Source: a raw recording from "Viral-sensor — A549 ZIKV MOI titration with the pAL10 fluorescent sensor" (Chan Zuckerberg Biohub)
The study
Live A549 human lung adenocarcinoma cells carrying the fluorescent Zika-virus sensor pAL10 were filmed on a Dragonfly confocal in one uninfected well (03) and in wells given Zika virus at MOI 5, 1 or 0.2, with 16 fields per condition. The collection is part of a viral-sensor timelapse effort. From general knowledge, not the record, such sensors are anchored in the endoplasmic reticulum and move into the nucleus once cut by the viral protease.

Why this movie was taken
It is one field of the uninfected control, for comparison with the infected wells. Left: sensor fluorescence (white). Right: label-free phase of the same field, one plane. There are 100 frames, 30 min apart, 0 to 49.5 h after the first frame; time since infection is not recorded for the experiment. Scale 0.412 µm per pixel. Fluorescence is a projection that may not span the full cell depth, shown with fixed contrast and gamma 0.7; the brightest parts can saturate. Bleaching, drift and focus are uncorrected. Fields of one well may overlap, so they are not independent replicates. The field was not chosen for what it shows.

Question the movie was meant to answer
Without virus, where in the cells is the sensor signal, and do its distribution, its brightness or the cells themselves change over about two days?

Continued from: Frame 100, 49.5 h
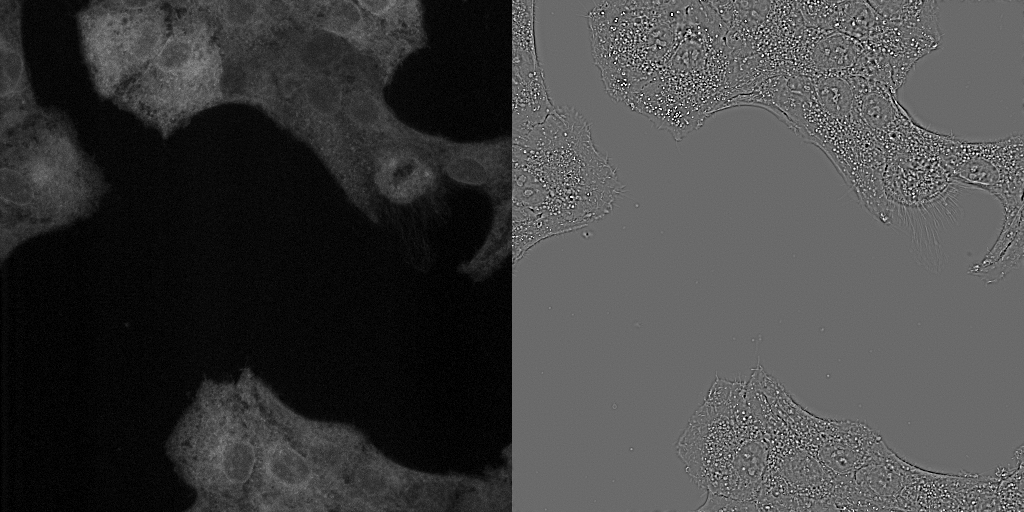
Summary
Uninfected A549 cells keep the pAL10 sensor in their cytoplasm, probably on ER and nuclear envelope, leaving spread-cell nuclei as dim, often rimmed ovals from 0 to 49.5 h. This is what an uncut, membrane-tethered sensor should do, although no ER marker confirms the location.

Around that stable pattern, the cells move and repeatedly divide. A spindle-shaped cell is stretched between the cluster and an anchored tip until 17 h, when it withdraws and probably divides; a tapered daughter re-occupies the same tip by 18 h. Roaming neighbours extend lamellae, touch and withdraw, then by 36-39 h form a bridge to the cluster, whose margins become smooth and concave, suggesting shared tension.

Probable divisions recur through the movie: an opposite cell at 9-10.5 h, the spindle cell at 17-18 h, its cluster neighbour at 18.5-19.5 h, an opposite cell at 28.5-29.5 h, an edge cell at 35.5-36.5 h, two more opposite cells at 39-40 and 40.5-41 h, and the cluster's corner cell at 47-48 h. The tapered cell rounds at 49.5 h, probably entering mitosis.

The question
The movie answers the location question clearly for this field: sensor is cytoplasmic, and no readable interphase nucleus shows lasting gain. In sampled spread cells, nuclear signal is about 0.55-0.95 of the surrounding cytoplasm, with no upward trend from 0 to 49.5 h; overlying cytoplasm probably contributes to it. Rounded or thick cells are exceptions to readability, as at 19.5 and 29 h, but exclusion returns as they flatten. Two other fields of this well, inspected at intervals, also keep dim, rimmed nuclei, whereas in one MOI 5 field many nuclei become three or more times brighter than their cytoplasm by about 17 h. So the readout is easy to see when it occurs.

Brightness is answered only partly. Average cell signal falls by about 40% here, but by only about 24% and 5% in the two other fields, so the loss is not uniform; thinning, bleaching, focus and lamp changes cannot be separated. The cells do change, through movement and division, with no clear death. Fields of one well cannot give a false-positive rate.

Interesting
1. Division briefly makes exclusion unreadable, but does not obviously mimic cleavage. Chromosomes appear sensor-poor at 18.5, 28.5, 40.5, 47 and 49.5 h, rounded bodies glow evenly, and rimmed nuclei return within about 1-2 h (29.5-30 h, 41.5-42 h, 48-49 h). I am confident of the transience, less of when the envelope opens. Image z-stacks with a histone marker and a non-cleavable sensor.

2. Daughters reuse the mother's footprint, but neighbours can take part of it. Daughters respread over fibres at 17.5-18, 29.5-30.5 and 47.5-49.5 h, and at 18 h the tip returns to within a few micrometres of its old site; at 29.5-31.5 h an adjacent cell fills the rest of the fan. In other cultured cells, retraction fibres guide daughters back into the mother's footprint [PMC7614879]. Confidence is good for the pattern, tentative for guidance. Cut fibres by laser during rounding.

3. One tip site is held within about 4 µm from 18 to 49 h while the nucleus shifts, and the large withdrawals there come only at 17 and 49.5 h, both with the smooth nuclear oval lost. That fits adhesions dismantled at mitotic entry; in other cells CDK1-cyclin B1 triggers kindlin loss and focal-adhesion disassembly then [PMC9106588]. Two events make the link more likely, not proven. Image paxillin with a cell-cycle reporter, and test whether CDK1 inhibition prolongs anchorage.

